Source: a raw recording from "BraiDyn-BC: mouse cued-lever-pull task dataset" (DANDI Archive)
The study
Water-restricted, head-fixed mice learned over 15 sessions to pull a lever after a tone for water while the dorsal cortex was imaged; the dataset asks how cortex-wide activity relates to movement and learning. The same mice were also imaged at rest and, after training, anaesthetised during sensory stimulation.

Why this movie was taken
It is one of the post-training stimulation recordings, not chosen for its content. Male mouse VG1-GC#61 (VGluT1-Cre::Ai162, 135 days) expresses GCaMP6s in excitatory neurons, imaged through the intact skull; signals are population calcium, not single cells. Olfactory bulbs top, visual cortex bottom, left hemisphere left, though the picture may be rotated or mirrored. Left panel: blue-excited fluorescence, fixed contrast. Right panel: blue minus violet dF/F (reduces blood-flow signals; some remain on vessels), against each pixel's 25th percentile in this clip, -4.6% (black) to +18.3% (white). 0 to 59.4 s, 199 frames about 0.3 s apart, each averaging 9 raw frames. Flashing light to left eye: 3.9-4.9, 25.9-26.9, 53.6-54.6 s. Right-side stimulus (logged as whisker, type uncertain): 15.3-16.3, 39.4-40.4 s. No behavioural video; scale not recorded.

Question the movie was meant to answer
Does cortical activity change around each stimulus, where and when, and what happens between stimuli?

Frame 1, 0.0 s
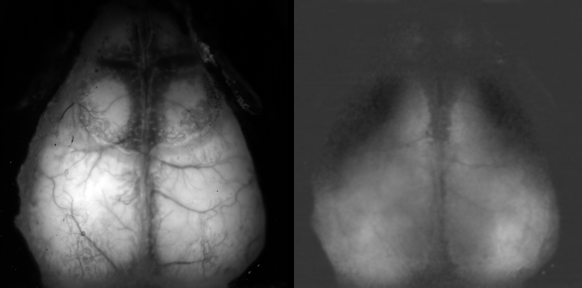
Excitatory neurons across both hemispheres of this mouse's dorsal cortex carry GCaMP6s, which brightens as calcium enters during firing. Each patch of signal sums cell bodies, dendrites and axons from many neurons, and because the indicator decays slowly, it lags and smooths their spiking. Thalamic input drives the sensory areas, while long-range and callosal axons couple areas within and across the hemispheres. The left-eye flashes should mainly recruit the opposite visual cortex, and the right-side stimulus, if it is whisker, the opposite barrel cortex. The experiment tests whether those responses stand out from ongoing activity, which under anaesthesia often comes as broad, slow waves of population up and down states.

No stimulus has been given yet, but the cortex is already active. Calcium is well above baseline in posterior and lateral cortex of both hemispheres, most strongly in the posterolateral cortex on the right, and moderately raised in the medial frontal strips. Anterolateral frontal cortex sits below its baseline on both sides. This near-symmetry suggests a spontaneous, bilaterally coordinated event, probably linked by callosal or shared subcortical input. One frame cannot show whether it is rising, fading or travelling. The dark lines follow vessels and the midline sinus, where residual blood signal makes neural readings unreliable.

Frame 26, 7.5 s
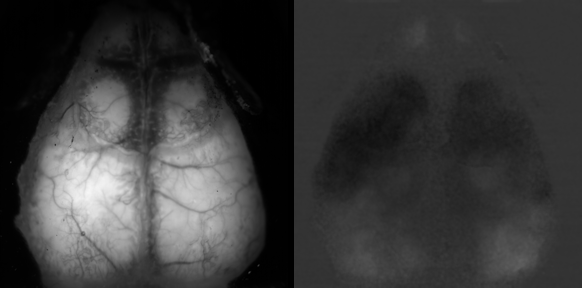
Excitatory activity repeatedly reorganises along the front-to-back axis in both hemispheres, as expected for slow population waves under anaesthesia. By 0.6–0.9 s the opening posterior event had faded, and frontal calcium rose by 1.2 s. Broad activity peaked at 1.5 s and again at 3.3 s, the second time building from frontal and mid-cortical, roughly somatosensory, tissue (2.4–2.7 s) while posterior cortex was low. This suggests frontal-to-posterior spread, probably through corticocortical and thalamic loops, though separate overlapping events could look similar.

The left-eye flash (3.9–4.9 s) arrives as that event fades, with both visual regions falling. By 4.2–4.5 s right posterolateral, probably visual, cortex has turned upward (about 3% to 7%) while the left keeps falling to about 1%; the left fills only at 4.8 s. That order is the one expected for crossed retinal input relayed through thalamus. The right side then peaks at 6.0 s, about 1 s after light-off, stronger than the left, as anterolateral frontal cortex passes through its trough at 5.7 s. Posterior events also arise without light, as at 0.0 s, so one trial cannot exclude a coincident wave.

By 7.5 s calcium has collapsed nearly everywhere, below baseline anteriorly, leaving weak posterior remnants. This probably reflects a down state that reaches frontal cortex first, with GCaMP6s decay prolonging the posterior tail.

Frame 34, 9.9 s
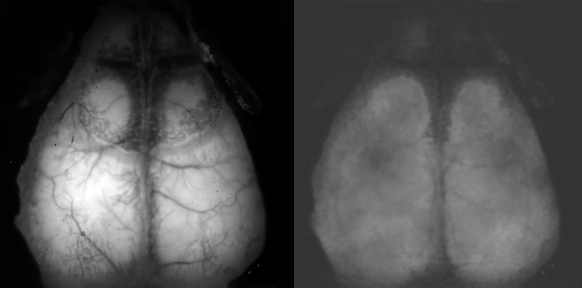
Excitatory neurons across the cortex enter a new active phase without a stimulus: the flash ended about 3 s before its first signs. By 8.1–8.4 s calcium rises along the anterolateral frontal strips of both hemispheres, extending toward lateral, probably orofacial, cortex by 9.0 s, while posterolateral cortex sinks below baseline. The troughs are staggered: frontal cortex was lowest at 7.5 s, posterolateral cortex only at 9.0 s.

Paired medial mid-cortical patches then rise, probably limb or trunk somatosensory cortex, separated from the frontal activity by silent tissue. That argues against simple neighbour-to-neighbour spread and favours long-range corticocortical, callosal or shared thalamic drive.

Between 9.0 and 9.6 s nearly all the dorsal cortex switches on, and by 9.9 s posterior areas have caught up, leaving small dimmer mid-lateral zones. The olfactory bulbs barely change, so a global illumination shift is unlikely; this is probably a synchronous up state.

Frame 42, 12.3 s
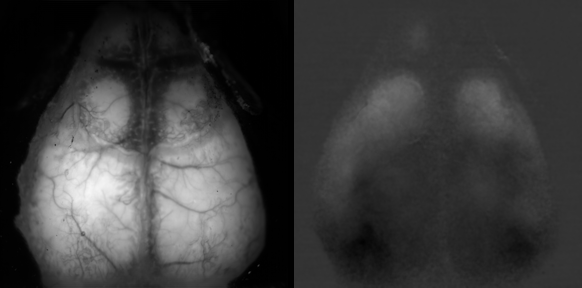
Excitatory neurons across the cortex pass through two broad active phases separated by a brief lull, with no stimulus in this interval, so the rhythm is probably generated internally. The first up state ends from the front: at 10.2 s frontal and mid-lateral calcium has fallen steeply while posterolateral cortex, strongest on the right, has barely begun to decline from its 9.9 s peak. By 10.8 s nearly everything is near baseline except weak posterior remnants and a medial mid-cortical patch on the right.

Activity returns widely by 11.1 s, but paired posterolateral zones lag and deepen into troughs. By 12.0 s only the anterolateral frontal strips are strongly active, fading by 12.3 s. This resembles the 8.4–9.0 s pattern, suggesting a recurring frontal–posterior alternation, probably through corticocortical and thalamic loops.

The near-uniform component switches on and off quickly for GCaMP6s and outlines vessels, so residual blood or subtraction signal may contribute; my earlier up-state reading is therefore less secure than the regional sequence.

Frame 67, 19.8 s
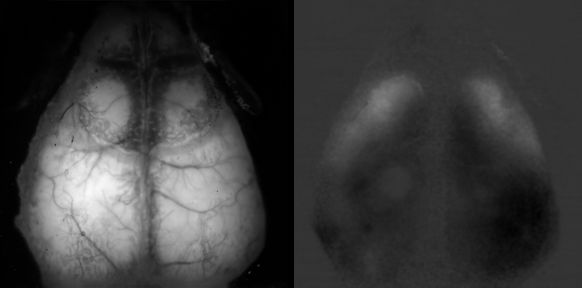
Excitatory neurons pass through a general low at 12.6–12.9 s and then another frontal–posterior alternation that spans the right-side stimulus (15.3–16.3 s). From 13.2 s the anterolateral frontal strips strengthen and extend laterally, while paired posterolateral zones stay in troughs at the bottom of the display range until stimulus onset. Posterior cortex switches on with the stimulus: calcium first lifts on the right at 15.3 s, both sides are rising at 15.6 s, and the left overtakes by 15.9 s. By 16.2 s posterolateral, probably visual, cortex is most active, more on the left, and medial mid-cortical patches are low.

This switch has no posterior forerunner, so the stimulus may have triggered it. However, the first recruitment is on the same side as the stimulus, not the opposite side expected for crossed input; the peak probably lies behind barrel cortex, and the preceding frontal phase could have led to it anyway. One trial cannot decide.

Posterior activity fades by 16.8 s, revives weakly at 17.4 s with the frontal strips, and most cortex is below baseline by 18.3–18.6 s. After a weak broad phase at 19.2 s, stronger posteriorly on the left, the frontal strips dominate by 19.8 s with a much deeper posterolateral trough on the right, so hemispheric coupling is not strict.

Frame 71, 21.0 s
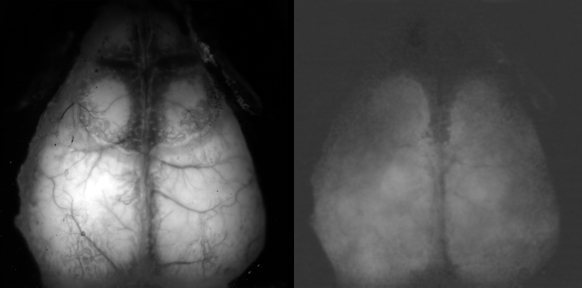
Excitatory neurons repeat the 8.4–9.9 s sequence, again with no stimulus: the right-side stimulus ended 4.7 s before this frame. Paired medial mid-cortical patches, probably limb or trunk somatosensory cortex, strengthen from 20.1 to 20.7 s, the left leading slightly, while the anterolateral frontal strips fade. Medial frontal cortex falls to a trough at 20.1–20.4 s, so silent tissue again separates the two active zones. This recurrence favours long-range corticocortical or thalamic recruitment along a preferred route over simple local spread.

Activity then becomes broad. By 20.7 s the cortex around the patches and left lateral cortex are rising, while right posterolateral cortex, the deepest trough, lags; by 21.0 s it has joined but is still weaker than the left, and the left patch remains strongest. Such a trough-to-active switch within about 0.6 s fits a synchronous down-to-up transition. The bulbs stay flat, but vessels stand out again, so residual blood signal may add to the uniform part; the staggered patches are the firmer neural evidence.

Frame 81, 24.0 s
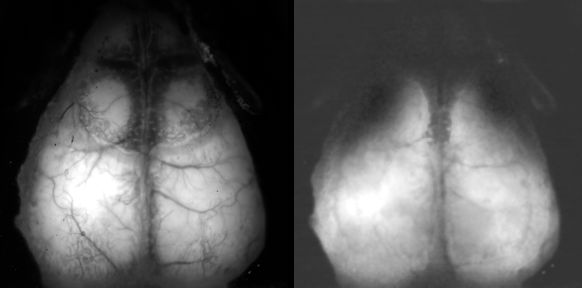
Excitatory neurons run through two posterior-weighted active phases without any stimulus. The first peaks by 21.6 s in posterior cortex of both hemispheres, stronger on the left, and fades to a partial lull by 22.5 s, when somatosensory and posterior calcium is still above baseline and the mid-cortical patches persist best. A second phase then grows from these patches into paired bands across probable somatosensory cortex by 23.1–23.4 s, leaving posterolateral, probably visual, zones comparatively quiet. By 24.0 s those zones have joined, and left lateral cortex, possibly barrel cortex, reaches the top of the display range, so its true peak is unknown.

Anterolateral frontal cortex stays low or below baseline while medial frontal cortex rises with the posterior areas, so a uniform illumination or blood artefact cannot explain the pattern. No anterolateral frontal phase is visible between the two events, so the frontal–posterior alternation I described is not obligatory. Somatosensory circuits can probably lead a wave themselves, recruiting visual cortex through corticocortical or thalamic connections. The next flash will therefore meet an already highly active cortex unless this phase ends first.

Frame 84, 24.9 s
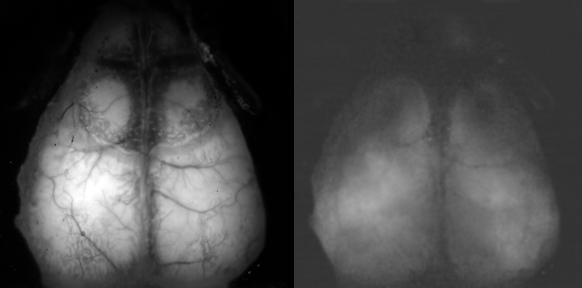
Excitatory neurons across posterior cortex pass the peak of this active phase and fade steeply together, about 1 s before the next flash. Calcium is still rising at 24.3 s in right posterolateral, probably lateral visual, cortex, and the left lateral focus remains at the display limit, so the wave's last recruits are posterolateral. Both hemispheres then dim steeply at 24.6 and 24.9 s, with medial frontal and posteromedial cortex falling lowest while the probable somatosensory bands and right posterolateral cortex keep the most signal. That remnant was also among the strongest activity, so slow GCaMP6s decay could explain it without continued firing.

Anterolateral frontal cortex is briefly out of step: its most anterior part recovers from about baseline at 24.0 s to about 2% at 24.6 s, when posterior cortex is already falling, then slips with the rest at 24.9 s. A uniform artefact cannot explain the difference at 24.6 s, although the shared fall may include residual blood signal. The recovery is too weak to count as a frontal phase. The flash should now meet a waning cortex rather than the highly active one I anticipated.

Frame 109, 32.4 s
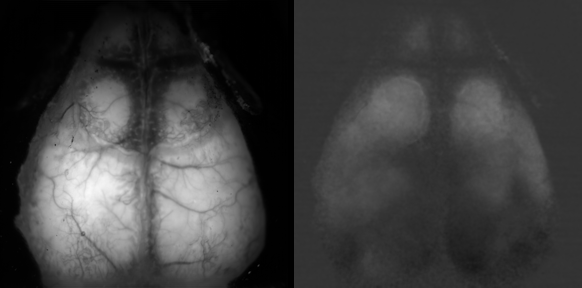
Excitatory neurons in right posterolateral, probably visual, cortex lead the left during the flash (25.9–26.9 s), and a late, strong right focus follows. At 25.8 s posterior cortex is below baseline on both sides while the somatosensory bands stay active. By 26.1–26.4 s right posterolateral cortex rises to about 7% against 3% on the left, as expected for crossed left-eye input; by 26.7 s both sides are active in a broad wave. Frontal and medial cortex had begun to recover at 25.8 s, so thalamic drive may have biased an impending wave rather than started it.

At 27.3–27.9 s the broad wave ebbs and partly returns, but the right focus climbs alone to about 16%, peaking 1 s after light-off while the left stays near 9%. It stays high and reaches the display limit at 28.8 s, when posterior and medial frontal cortex are active again. Recurrent cortical and thalamocortical firing probably sustains it. By 30.0 s anterolateral frontal cortex is in a deep trough and posterior remnants persist; a weaker, left-biased posterior event peaks at 30.9–31.2 s. By 32.4 s the frontal strips dominate, resuming the alternation. The bulbs now brighten weakly and stay raised as cortex collapses, so they are no longer the flat reference I used earlier.

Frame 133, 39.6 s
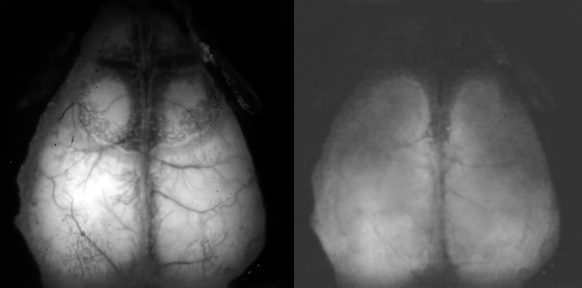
Excitatory neurons run through one more spontaneous cycle, then activate almost everywhere around the right-side stimulus (onset 39.4 s). Frontal cortex and paired mid-cortical, probably somatosensory, patches peak together at 33.0 s while posterolateral, probably visual, zones stay near baseline; by 33.6–34.2 s the frontal phase has gone, the fading patches outlast it and the visual zones sink. By 34.8–35.1 s most cortex is silent, with only weak anterolateral frontal activity. By 36.0 s medial and somatosensory cortex have recovered while the posterolateral zones lag; by 36.6 s these lead, especially on the left, with a remnant at 37.2 s. A general collapse at 38.1–38.4 s is deepest frontally, probably a down state.

The next up state starts before the stimulus. Mid-cortical tissue, led by the left, lifts at 38.7 s and is clearly active at 39.0 s, with frontal and posteromedial cortex following. By 39.6 s both hemispheres are strongly active, most in left posterior cortex. Right-side input therefore did not start this wave, though it could have enhanced its posterior part; no discrete barrel focus appears. Because left posterior dominance also occurred at 36.6–37.2 s without a stimulus, the left bias is weak evidence for an evoked response. The bulbs stay near baseline, but dark vessels suggest some residual blood signal.

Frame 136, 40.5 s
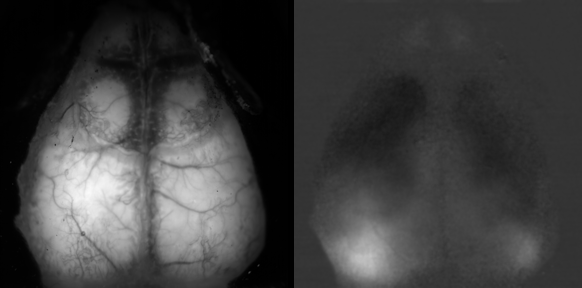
Excitatory neurons in left posterolateral, probably visual, cortex outlast the broad activation and form a compact focus, with a smaller mirror-image partner on the right. By 39.9 s the left focus reaches the display limit while frontal calcium is already falling. At 40.2 s the widespread component has largely gone. By 40.5 s both foci are dimming, and anterolateral frontal and mid-lateral cortex lie below baseline, more deeply on the left.

The collapse begins before the right-side stimulus ends (40.4 s), so continued input does not hold the cortex active; inhibition and withdrawal of recurrent drive probably end the phase. The paired foci suggest callosal or shared thalamic coupling.

The focus grows during the stimulus, about 17% on the left against 10% on the right, but the wave it crowns began 0.7 s earlier and already favoured the left. Input may have enhanced the left side; it cannot be credited with the wave. The focus lies behind expected barrel cortex and fits a whisker response poorly, so a spontaneous wave or a different stimulus modality remains possible. The drop is fast for GCaMP6s and vessel contrast fades with it, so residual blood signal may contribute.

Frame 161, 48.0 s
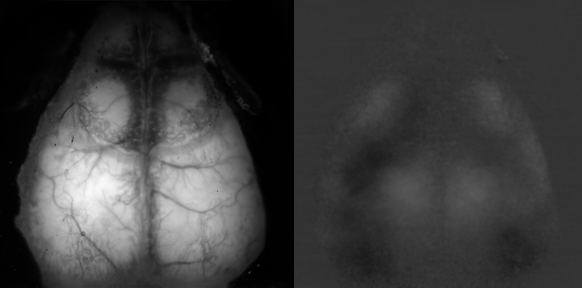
Excitatory neurons return to spontaneous frontal–posterior alternation after the right-side stimulus, which ended at 40.4 s. Posterior activity has not finished with the collapse I described at 40.5 s: left-biased posterior cortex rises again at 41.1–41.4 s while frontal cortex is in a trough, and by 42.3 s medial frontal and mid-cortical tissue have joined. That spread suggests renewed recruitment rather than slow indicator decay alone. The same order then repeats: at 43.2 s anterolateral frontal cortex is in a deep bilateral trough as left-biased posterior cortex rises once more, and most cortex follows by 44.1 s.

A left mid-lateral trough persists through both events, to about 45 s. At 45.6 s the anterolateral frontal strips dominate while mid-cortical bands are low, and broad activity peaks at 46.2–46.5 s. Vessels and midline stand out in the broad states, so residual blood signal may contribute.

After a general low at 47.7 s, the paired medial, probably somatosensory, patches are active again by 48.0 s beside weak frontal strips and posterolateral troughs. This recurring arrangement, now over 7 s after stimulation, supports an internally generated, bilaterally coupled route, probably through callosal or shared thalamic connections.

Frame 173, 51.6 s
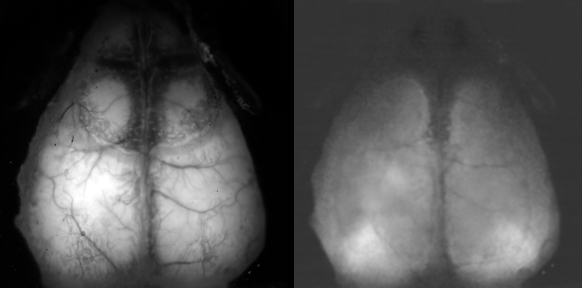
Excitatory neurons in the left hemisphere carry a spontaneous wave from somatosensory to visual cortex, at least 7 s after the last stimulus and 2 s before the next flash. During the broad activation at 48.6–48.9 s right posterolateral cortex rises with the rest, while its left counterpart stays in a trough. By 49.2–49.5 s activity concentrates in probable somatosensory bands, strongest on the left. As that focus fades, from 49.8 s, anterolateral frontal cortex is deeply silent and left posterolateral cortex climbs. At 50.4 s compact, paired posterolateral foci, now stronger on the left, stand out from quiet cortex, suggesting visual circuits recruited through corticocortical, callosal or shared thalamic input. Waves from somatosensory to visual cortex are a recurring motif in anaesthetised mice [PMC5401891].

The right lead at 48.6–49.8 s and the left-biased pair both arise without stimulation, so neither bias alone proves an evoked response.

The foci persist at 51.0 s as frontal cortex recovers, then sit within broad activation by 51.6 s. Vessels reappear, so residual blood signal may add to that uniform component, though the bulbs dip slightly, arguing against a global brightening.

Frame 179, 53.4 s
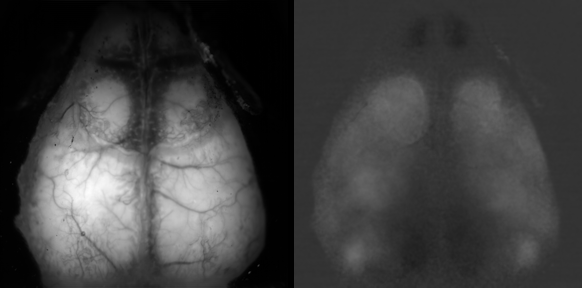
Excitatory neurons in posterior cortex complete a second, broad wave on top of the posterolateral foci, and a new frontal phase starts about 0.5 s before the next flash. At 51.9 s both posterolateral, probably visual, foci peak, the left at the display limit, while anterolateral frontal cortex is already falling. It reaches its trough at 52.5–52.8 s as posterior calcium declines, so the two ends of the cortex are out of step rather than dimming together.

By 53.1 s frontal cortex has climbed back to just above baseline, and by 53.4 s it is clearly active on both sides, while posteromedial cortex has sunk to or slightly below baseline. The quick rise suggests fresh recruitment, probably thalamic or corticocortical. The shrinking posterolateral foci and somatosensory patches could be slow GCaMP6s decay alone. The bulbs stay slightly below baseline as frontal cortex brightens, arguing against a shared illumination change.

The left-eye flash will therefore meet a waning visual cortex, with residual signal still in its expected right-side target.

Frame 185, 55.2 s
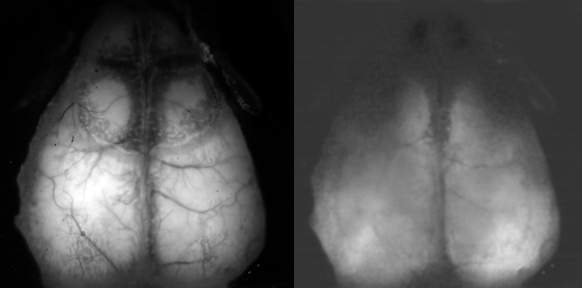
Excitatory neurons in right posterior, probably visual, cortex give the most convincing left-eye flash response of the clip (light 53.6–54.6 s). At 53.7 s the frontal phase is still building and posterior cortex is near its trough on both sides, apart from fading foci. By 54.0 s calcium rises across right posterolateral cortex while the left stays low, as expected for crossed retinal input relayed through thalamus.

By 54.3 s activity spans most of the right hemisphere; a left posterolateral trough persists at 54.6 s and fills only by 54.9 s. The response has probably tipped a receptive cortex into a broad up state, recruiting the left through callosal or thalamocortical connections. By 55.2 s, after light-off, both posterolateral zones are still brightening, the right near the display limit, as anterolateral frontal cortex falls. Recurrent firing and slow GCaMP6s kinetics could both contribute.

The same right-before-left order followed the flashes at 4.2–4.5 s and 26.1–26.4 s, so all three trials agree, although a right lead also occurred spontaneously at 48.6–49.8 s.

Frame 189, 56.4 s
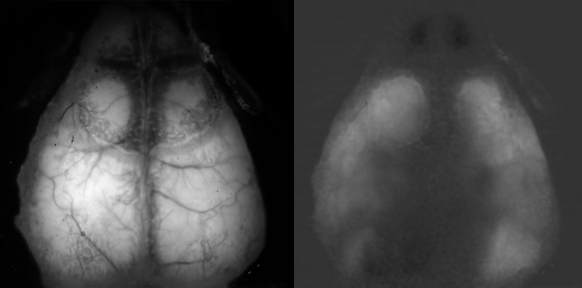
Excitatory neurons in right posterolateral, probably visual, cortex reach their peak at 55.5 s, about 0.9 s after light-off, as the weaker left focus is already fading. Late right-sided peaks also followed the earlier left-eye flashes, at 6.0 and 27.9 s, so in all three trials the right side peaks about 2 s after light onset. The delay suggests that recurrent cortical or thalamocortical firing, together with slow GCaMP6s kinetics, prolongs the response beyond direct retinal drive.

The wave then hands over to frontal cortex. Anterolateral frontal activity returns from 55.5 s, before posterior cortex has quietened, and extends along the lateral margins by 56.1–56.4 s. Medial frontal, somatosensory and posteromedial cortex meanwhile fall to about baseline or slightly above it. The flash has therefore not abolished the frontal–posterior alternation, though it may have shifted its timing. By 56.4 s the right focus still exceeds the left, a remnant that could be indicator decay. Vessel contrast fades with the broad component, so residual blood signal may contribute there, but not explain the opposing frontal rise.

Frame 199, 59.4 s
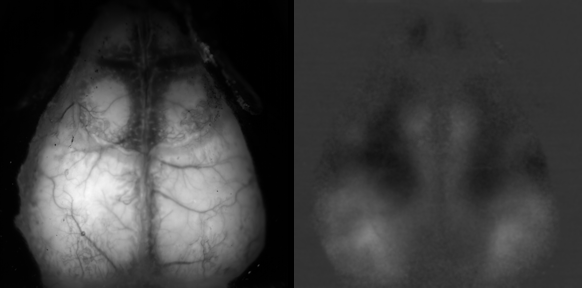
Excitatory neurons run one more frontal–posterior cycle without a stimulus, ending over 4 s after light-off. The right-sided flash remnant is almost gone by 57.0 s, and by 57.3 s a deep trough spans medial frontal and mid-cortical tissue, leaving weak anterolateral frontal activity and a compact left posterolateral focus. The frontal strips strengthen again by 57.9 s as posterior cortex sinks. By 58.5 s nearly all cortex is active except a left mid-lateral trough; vessels stand out, so residual blood signal may contribute.

By 58.8 s activity concentrates in paired posterolateral, probably visual, foci and medial strips while anterolateral frontal cortex falls. By 59.4 s these fade as troughs deepen across probable somatosensory cortex on both sides, so regional inhibition or lost recurrent drive probably ends the phase unevenly.

This near-symmetric spontaneous event resembles the late flash response in place and sequence, but it lacks the right-sided lead. The evoked case therefore rests on timing and right-sided lead in all three flash trials, while the right-side stimulus shows no response clearly separable from the ongoing waves.

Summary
Excitatory neurons in dorsal cortex, coupled by corticocortical, callosal and thalamic connections, kept generating broad waves, as expected under anaesthesia, with a new active phase about every 2–3 s. Calcium often alternated between anterolateral frontal cortex (peaks at 9.6, 12.0, 14.7, 33.0, 45.6, 56.4 s) and posterior cortex (6.0, 15.9, 21.6, 28.8, 51.9, 55.5 s), with near-general lows between some phases (7.5, 12.9, 18.3, 34.8, 38.4, 47.7 s). The alternation was loose: over the clip the two ends were almost uncorrelated, and two posterior-weighted phases occurred without an anterolateral frontal phase between them (21–24 s). Paired medial, probably somatosensory, patches often became active during the handover (9.3, 20.4, 48.0 s), and at 49.2–50.7 s activity passed from somatosensory to posterolateral, probably visual, cortex on the left, a known wave motif in anaesthetised mice [PMC5401891]. Matching areas of the two hemispheres were tightly coupled, least so in posterolateral cortex. After each left-eye flash right posterolateral cortex rose before the left. GCaMP6s smooths these events, and vessel outlines during the broadest ones (for example 51.6 s) warn of residual blood signal.

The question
Partly answered. All three flashes were followed within about 0.6 s by right posterolateral cortex rising ahead of the left (4.2–4.5, 26.1–26.4, 54.0–54.6 s), and by a right-sided peak about 2 s after onset (6.0, 27.9, 55.5 s). Few shifted stimulus timings (under about 5%) give as large a right bias, and another mouse in this dataset also responded to left-eye flashes first in right posterior cortex. A flash-evoked response is therefore likely, although each one merged with ongoing waves, the second began as a wave was already recovering, and a right lead also occurred spontaneously at 48.6–49.8 s. Slow-wave responses in mice depend on a refractory period after the previous wave [PMC9722264], which may explain why the trials differ. The right-side stimulus remains unresolved. At 15.3 s a broad posterior switch coincided with onset but started on the right; at 39.4 s the wave had begun 0.7 s earlier, already favouring the left. A missing barrel focus is weak evidence, because whisker-pad stimulation in another mouse evoked broad, bilateral waves. Between stimuli the answer is clear: cortex remained strongly active in shifting regional waves.

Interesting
1. Medial frontal cortex follows the mid-cortical patches and posteromedial cortex more closely than it follows neighbouring anterolateral frontal cortex, and is often high while the latter is low (0.0, 24.0, 28.8, 58.8 s). It may belong to a midline–posterior network. The pattern is fairly secure, its wiring unknown. Seed correlations across mice, followed by projection tracing or silencing medial frontal cortex, would test this.

2. The paired medial mid-cortical patches become active across silent tissue from the frontal strips (9.3, 20.4, 48.0 s). They could be a relay recruited by long-range or thalamic input. But patch activity also outlasted other areas without recruiting posterior cortex (13.2 s on the right, 34.2 s), so it is not sufficient. Faster imaging could order the onsets, and silencing the patches should delay posterior recruitment if they are a relay.

3. Troughs can be one-sided, as in right posterolateral cortex at 19.8 s and left mid-lateral cortex at 44.4 and 58.5 s. Local inhibition or recent activity may override callosal coupling. The asymmetry is clear, the cause uncertain. Bilateral electrode recordings and callosal silencing could test it, and would also exclude blood artefacts.

